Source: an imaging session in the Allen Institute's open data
# Roused by running, steered by pictures: VIP cells in the visual cortex of a mouse that mostly sat still

For most of an hour, fourteen inhibitory neurons in this mouse's primary visual cortex did very little. The mouse watched flashing photographs, licked for water and, halfway through, gave up. The cells came alive together mainly when it took a few steps. Then the photographs ended and the screen went plain grey. Their resting activity tripled and stayed high for five minutes, although the same grey screen had done little before the task.

By the end of the hour, the pictures therefore seem to have been holding the resting cells down, some more than others. The cells largely agreed on which photographs brought the most activity and which the least. Running raised that activity without erasing the difference, and the strongest bursts of all came when the mouse ran with something to look at. Over the hour, the cells also became more apt to fire in brief gaps in the picture stream. The likeliest reading is that arousal pushes these cells up while the visual scene both excites and inhibits them, in a balance that differs from picture to picture.

## The cells and the experiment

VIP cells are cortical interneurons named after a peptide they make, vasoactive intestinal peptide. Other work has shown that they mainly inhibit somatostatin interneurons, which in turn inhibit the excitatory pyramidal cells. An active VIP cell can thus lift a brake on its neighbourhood. Somatostatin cells inhibit VIP cells in return, and the two have opposite tastes: somatostatin cells favour high contrast, which suppresses many VIP cells (Millman et al. 2020, PMC7591255). Locomotion excites VIP cells, in part through nicotinic acetylcholine receptors, although during visual stimulation it excites somatostatin cells too (Pakan et al. 2016, PMC5030095).

The cells here lay 175 micrometres deep, in layer 2/3, in a five-month-old female, head-fixed on a wheel. They carried the calcium indicator GCaMP6f and were imaged 31 times a second. In the Allen Institute's change-detection task, a photograph flashes for a quarter of a second every three quarters of a second, with grey in between, and a lick earns water when it changes to another of the eight in the set. Four percent of flashes were skipped. Five minutes of grey screen came before and after the task, and a short repeated film came last. This was only the mouse's second session with these photographs, so they were no longer new but far from overlearned.

Activity below means fluorescence above a cell's resting floor, in percent, and changes are in percentage points. A nearly silent cell reads 1 to 2%, and one bright cell supplies about a third of the population mean. A trace of screen light reached the detector within one imaging frame of the logged flash onset, which confirms the timing. It was subtracted along with the glow of the surrounding tissue.

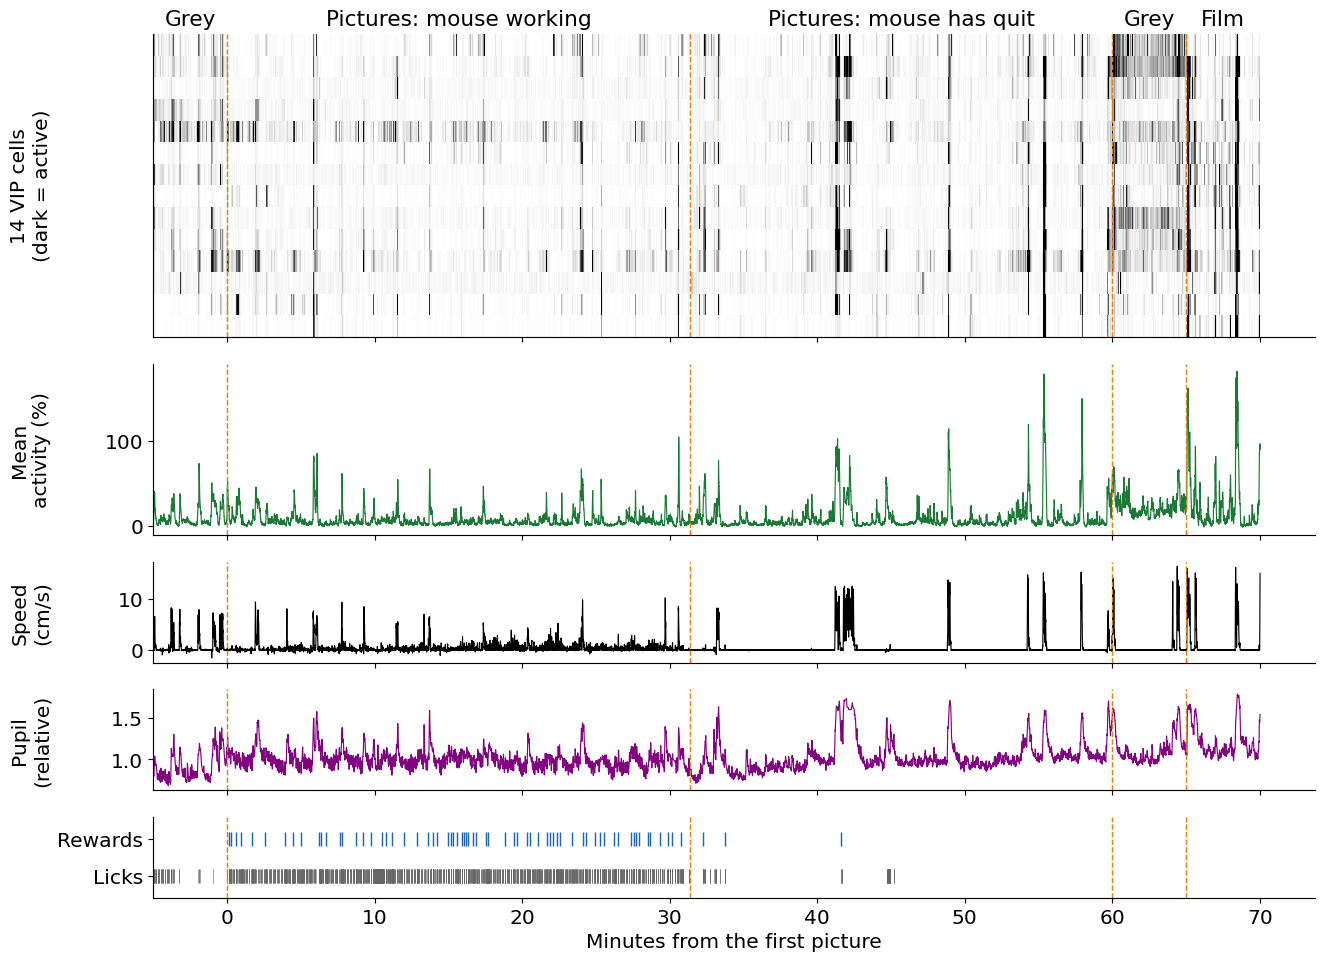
The figure shows the whole session. For 31 minutes the mouse worked, catching 61 of 75 changes. It was impatient, starting a bout of licks about every 5.6 seconds and also licking on 4 of 12 sham changes. Afterwards it caught only 3 of 170. The dark vertical stripes in the cells' activity line up mostly with brief runs. The broad dark patch near the end is the second grey screen.

## 1. A few steps recruit every cell

The mouse ran for just 7% of the session, in 35 bouts with a median length of 7.5 seconds and a mean speed of 6 cm/s. Those bouts held 58% of the summed amplitude of the cells' brief calcium transients. Mean activity rose from 7% at rest to 50%. Every cell rose, by 3 to 11 times, and each rise exceeded what randomly displaced bouts gave (p < 0.01).

The cells did not start together. The earliest reached half its running level a second before the run began, and the last 1.8 seconds after. The population as a whole did not reliably lead or lag the wheel. When the mouse stopped, activity halved in 1.2 seconds, whereas the pupil took 4.3 seconds to shrink halfway back.

Running and arousal are hard to separate here, since activity correlated equally with speed (0.66) and pupil size (0.67). Both seem to count. With a similarly wide pupil, activity was 51% in running and 25% in stillness, though only 14 seconds of stillness qualified. Movement of the brain is a poor explanation: drinking shifted the tissue sideways more than twice as far as running did and produced no such burst. The known cholinergic input is the probable driver, but it was not measured.

## 2. The cells agree on the best and worst pictures

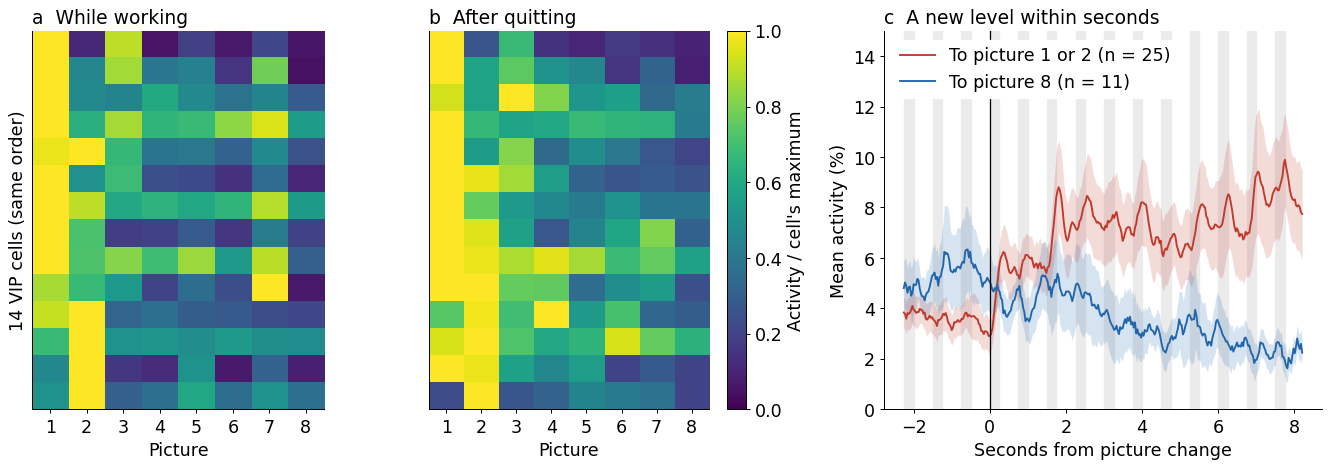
The pictures are numbered here from most to least effective, though pictures 4 to 7 were practically tied. In the still mouse, mean activity was 9.5% under picture 1, 8.8% under picture 2 and about 3% under picture 8. The pupil was practically the same size under the first and the last. All 14 cells distinguished the pictures (p < 0.05 against shuffled labels, 12 of them at p < 0.01), and nearly all still did after allowing for pupil, movement, licking and time.

The surprise is how much they agreed. Ten cells were most active under picture 1 and the other four under picture 2. None of the remaining six pictures was any cell's overall favourite, and picture 8 came last for ten cells. The preferences of a typical pair of cells correlated at 0.72, where merely waxing and waning together would give about 0.35. The agreement lay at the extremes: the five middle pictures had no lasting shared order.

These preferences survived the mouse's loss of interest (panels a and b). A cell's profile while the mouse worked matched its profile afterwards with a median correlation of 0.75, well above what shuffled pictures gave. Nine cells kept the same favourite. Activity patterns from one half of the session identified the picture in the other half 28% or 45% of the time, depending on the direction, against 12.5% by chance. Pupil, speed and licking did little better than chance. The cells also followed the film when the mouse was still. Their time courses matched with a median correlation of 0.69 between averages of several showings, and about 0.3 between single showings.

As a group, then, these cells report mostly one quantity about a scene. A reasonable guess is that it reflects how strongly the scene drives local somatostatin cells, with picture 8 driving them hardest. Shared excitation from nearby pyramidal cells could also produce the agreement. The photographs themselves were not available, so the feature that matters remains unknown.

## 3. Running scales up the flash response, and a picture can undercut running

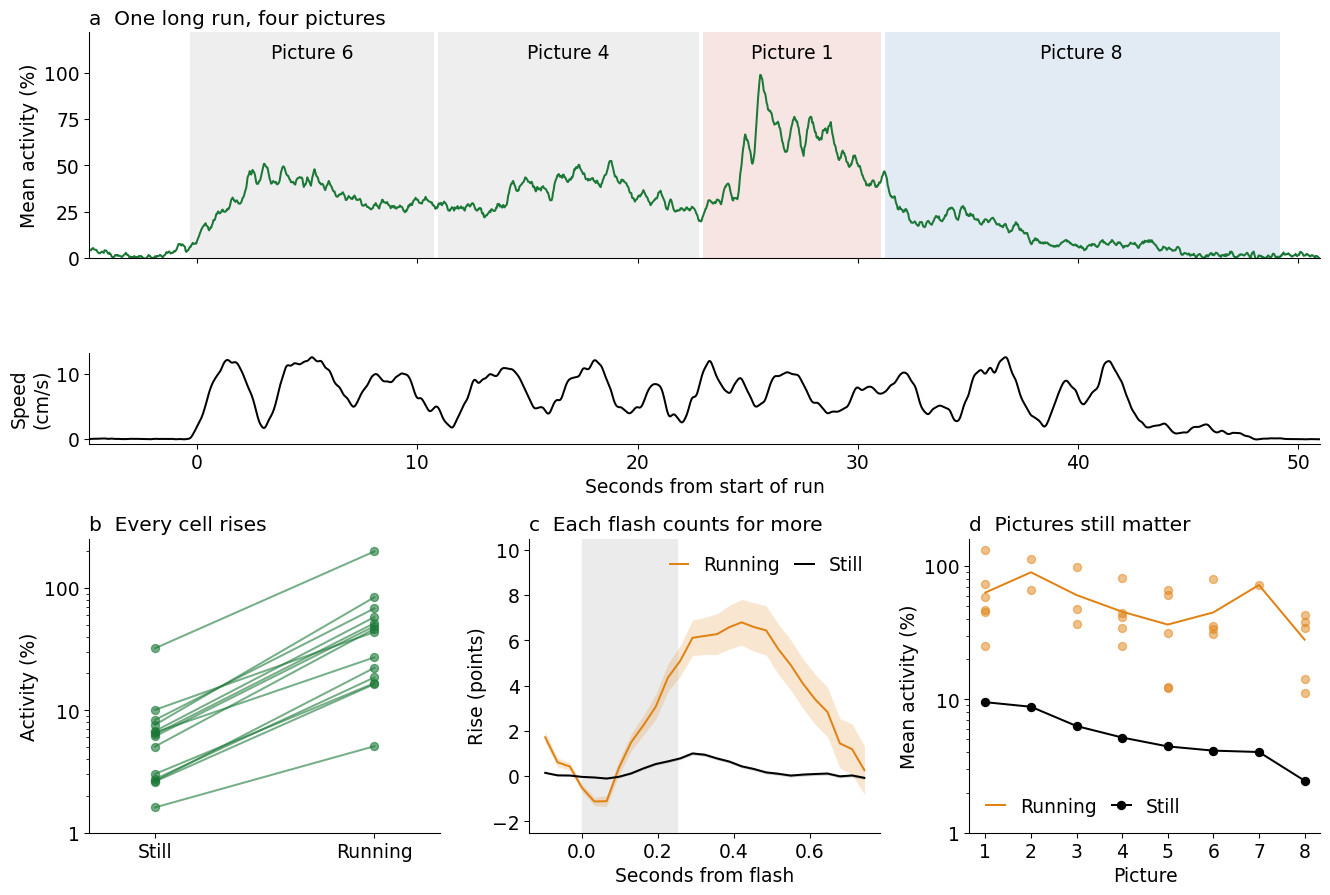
At rest, a single flash barely moved the population. It added 0.7 points, peaking about 0.3 seconds after onset. Nine cells rose reliably with each flash, one dipped, and four showed nothing clear. The cell that dipped was also the one that anticipated runs. During running the same flashes added 5.9 points, about eight times as much (panel c). The most affected cell went from 1.3 to 18.5 points.

This growth kept pace with the general lift (panel b). In both states, a flash added about a tenth of the ongoing activity. When the cells happened to reach 20 to 40% in the still mouse, a flash added about 3 points, not far from the 4 to 5 it added at such levels during running. The flash response thus grows whenever the cells are active, and needs no separate amplifier tied to running.

The picture ranking broadly carried over into running (panel d, where each orange dot is one stretch of running under one picture). Activity averaged 63% under picture 1, 90% under picture 2 and 28% under picture 8, even though the mouse ran no slower under picture 8 than under picture 1. Across the 31 stretches, the resting ranking predicted running activity after allowing for speed, pupil and time (rank correlation 0.49, p = 0.005). The sample is thin, picture 8 carries much of the effect, and the only stretch under picture 7 was well above prediction.

The longest run shows the effect directly (panel a). Activity held near 34% through two middling pictures, climbed to 56% under picture 1, and sank to 14% under picture 8 while the mouse kept going. Fatigue could explain that one decline, but the reverse also happened. On all three occasions when picture 8 gave way to another picture in mid-run, activity roughly doubled within two seconds, with no increase in speed.

Over the whole task, speed and pupil predicted 40% of the variation in population activity in held-out periods. Adding picture identity raised this to 51%. A plausible mechanism is that running brings the cells close to threshold, where the balance of visual excitation and inhibition has a large effect on firing. Part of the scaling may belong to the indicator, which brightens disproportionately as firing increases.

## 4. Repetition shrinks the flash response but not the level

A change to a favoured picture got a brief extra response. After the mouse had quit, when licking and reward hardly intruded, the first flash of a new picture added 1.5 points, against 0.7 for the last flash of the old one (147 changes, p = 0.01). The gain came almost wholly from changes to pictures 1 and 2, since the other six gave only 0.8. For those two, the rise fell from 3.7 points on the first flash to about 1 on later ones, partly because later flashes ride on fading calcium.

The overall level did not follow this decline. It went from 4.0% before a change to one of these pictures to 6.1% on the first flash, and was about 8% some five to eight seconds later. After a change to picture 8 it slid from 5.9% to 2.0%. Panel c of the picture figure shows the divergence for the changes followed by the longest undisturbed stretches. The difference also bridged the blanks: just before the next flash, activity was still about 9% under picture 1 and 3% under picture 8.

VIP cells are reported to grow more responsive during seconds of sustained stimulation (Heintz et al. 2022, PMC8873261). The climb after the first flash here does not establish that. It was too variable to be significant, and calcium left over from earlier flashes would produce a similar climb. The safe conclusion is that the extra response lasts about one flash, while the picture's hold on the level persists.

## 5. After the task, a blank screen lifts the resting cells for minutes

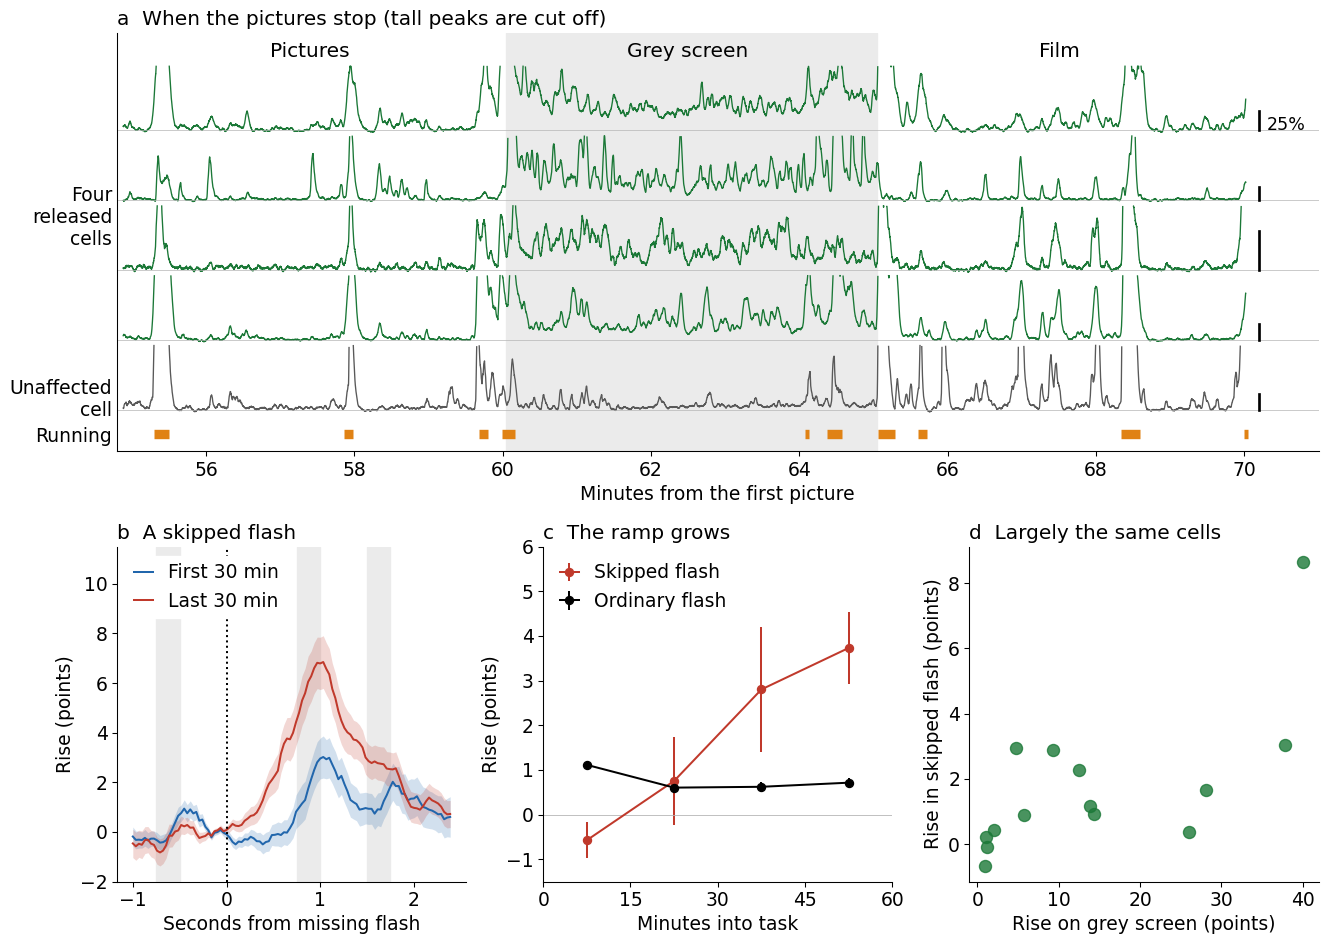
In the last ten minutes of pictures, the still mouse's VIP cells averaged 5.9%. On the grey screen that followed they averaged 20.1%, twice their level under the best picture. Eleven of the 14 rose clearly. Four rose six- to eightfold and spent nearly the whole period above their former floor (panel a). Three changed little, including the cell that had responded most selectively to picture 2.

The mouse did run as the pictures ended, but the plateau lasted through nearly four minutes of sitting. Pupil-linked arousal does not account for it. At matched pupil size, activity was 7% during pictures, 22% on grey and 11% during the film. That fall during the film, together with the cells that barely changed, argues against a drift in focus or illumination.

Two observations complicate the story. First, the grey screen before the task produced no comparable plateau, with a mean of only 5.2%. When the first picture appeared, activity leapt from 4% to 42% for a few seconds, as the pupil widened and the mouse sat still. The pupil was about a fifth smaller on that first grey screen, so the cells may have lacked the drive to fire even when unopposed. At matched pupil size it did have a small edge over the early pictures, 7.5% against 4.6%. Alternatively, an hour of pictures may have changed the cells.

Second, the advantage of grey vanished when the mouse ran. Activity averaged 50% in three runs on the late grey screen, against 81% in five runs during the last ten minutes of pictures and 98% in four during the film, at broadly similar speeds. The tallest peaks of the session all came with a scene on the screen.

Release from visually driven inhibition is a plausible mechanism for the plateau, and it fits the known suppression of VIP cells by high contrast. If so, by late in the session the small rise after each flash rode on a much larger, sustained suppression. But scenes seem to supply excitation too, which can win when the mouse runs.

## 6. The response to a missing flash emerges during the hour

Earlier work in this task found two modes. VIP cells are driven by novel pictures, whereas with familiar pictures they are suppressed and ramp up when a flash is skipped (Garrett et al. 2020, PMC7043888). On this second day with the pictures, the cells acquired the ramp while keeping a small rise to each flash.

In successive quarters of the hour, activity during a skipped flash changed by −0.6, +0.8, +2.8 and +3.7 points (panels b and c; 145 omissions in the still mouse, rank correlation with time 0.37, p < 0.001). Thirteen of the 14 cells responded more in the second half, when at least seven had a significant ramp. The ramp climbed through the gap and peaked about 0.3 seconds after the picture returned. This was no general gain in signal. Over the same quarters the rise to an ordinary flash roughly halved, and the resting level stayed near 6%.

Because the mouse quit midway, disengagement is an obvious rival. The ramp was already growing while the mouse worked (0.31, p = 0.006), and quitting added nothing significant once time was allowed for. Still, the trend was only about 0.2, and no longer clear, once licking had stopped or once an early drift in focus had settled. Growing familiarity, satiety and fading attention cannot be separated in one session.

The ramp need not signal surprise. The cells that ramped most tended to be those that rose most on the long grey screen (panel d; rank correlation 0.69, p = 0.006), where no flash could have been expected for long. The ramp may simply be the first second of the grey-screen plateau. Electrical recordings from visual cortex in this task similarly show firing that ramps straight through the moment of an omission, and omission responses that grow over the session (Nitzan and Buzsáki 2025, PMC12094227).

The ramp showed mainly when the cells started low. In the second half it was −0.2 points after pictures 1 and 2, against +4.3 after the others (p = 0.02), but the gap ended at 9 to 10% in both cases. No average ramp appeared in the 17 omissions during running. Fading calcium from the preceding flash could have hidden one in either case.

## 7. Reward and effort leave only a small mark

Reward rapidly activates most VIP cells across the cortex in mice learning an auditory task, with slower responses in visual cortex (Szadai et al. 2022, PMC9683790). Here there was no prompt population response. Across 54 rewards away from runs, activity in the first two seconds changed by −0.3 ± 0.7 points (mean and standard error). Two cells clearly fell, by about 4 points, and two clearly rose, by 1 to 2. Unrewarded licks were followed by a larger early rise, of 2.1 points. The strong tissue movement during drinking could have hidden a small response.

A rise of 4.2 ± 1.4 points did come 3.5 to 6 seconds after reward, as drinking ended and the pupil was widest. About one point of it was recovery from a lull before the reward. The rest could be the slow reward signal described for visual cortex, or simply arousal. The whole rise was about a tenth of the effect of running.

Even abandoning the task left the resting level unchanged, at 5.9% before and 6.1% after. Knowing the times of changes, omissions and licks improved the prediction of population activity only from 51% to 52%. In this mouse, the cells followed the body and the screen far more closely than the task.

## What this suggests about the circuit

The session shows a small group of VIP cells that rise together with movement and agree on their best and worst scenes. Late in the session they were more active at rest with no scene at all, yet reached their peaks when running met the right scene. If they inhibit somatostatin cells as VIP cells do elsewhere, the relief they give pyramidal cells is not a fixed bonus for running. It is large for some scenes and small for others.

That remains an inference from fourteen cells in one animal, with neither their inputs nor their targets recorded. It does make a testable prediction. If inhibition sets the preferences, somatostatin cells in the same patch of cortex should favour picture 8 over pictures 1 and 2, and silencing them should shrink both the differences between pictures and the resting contrast between pictures and grey.

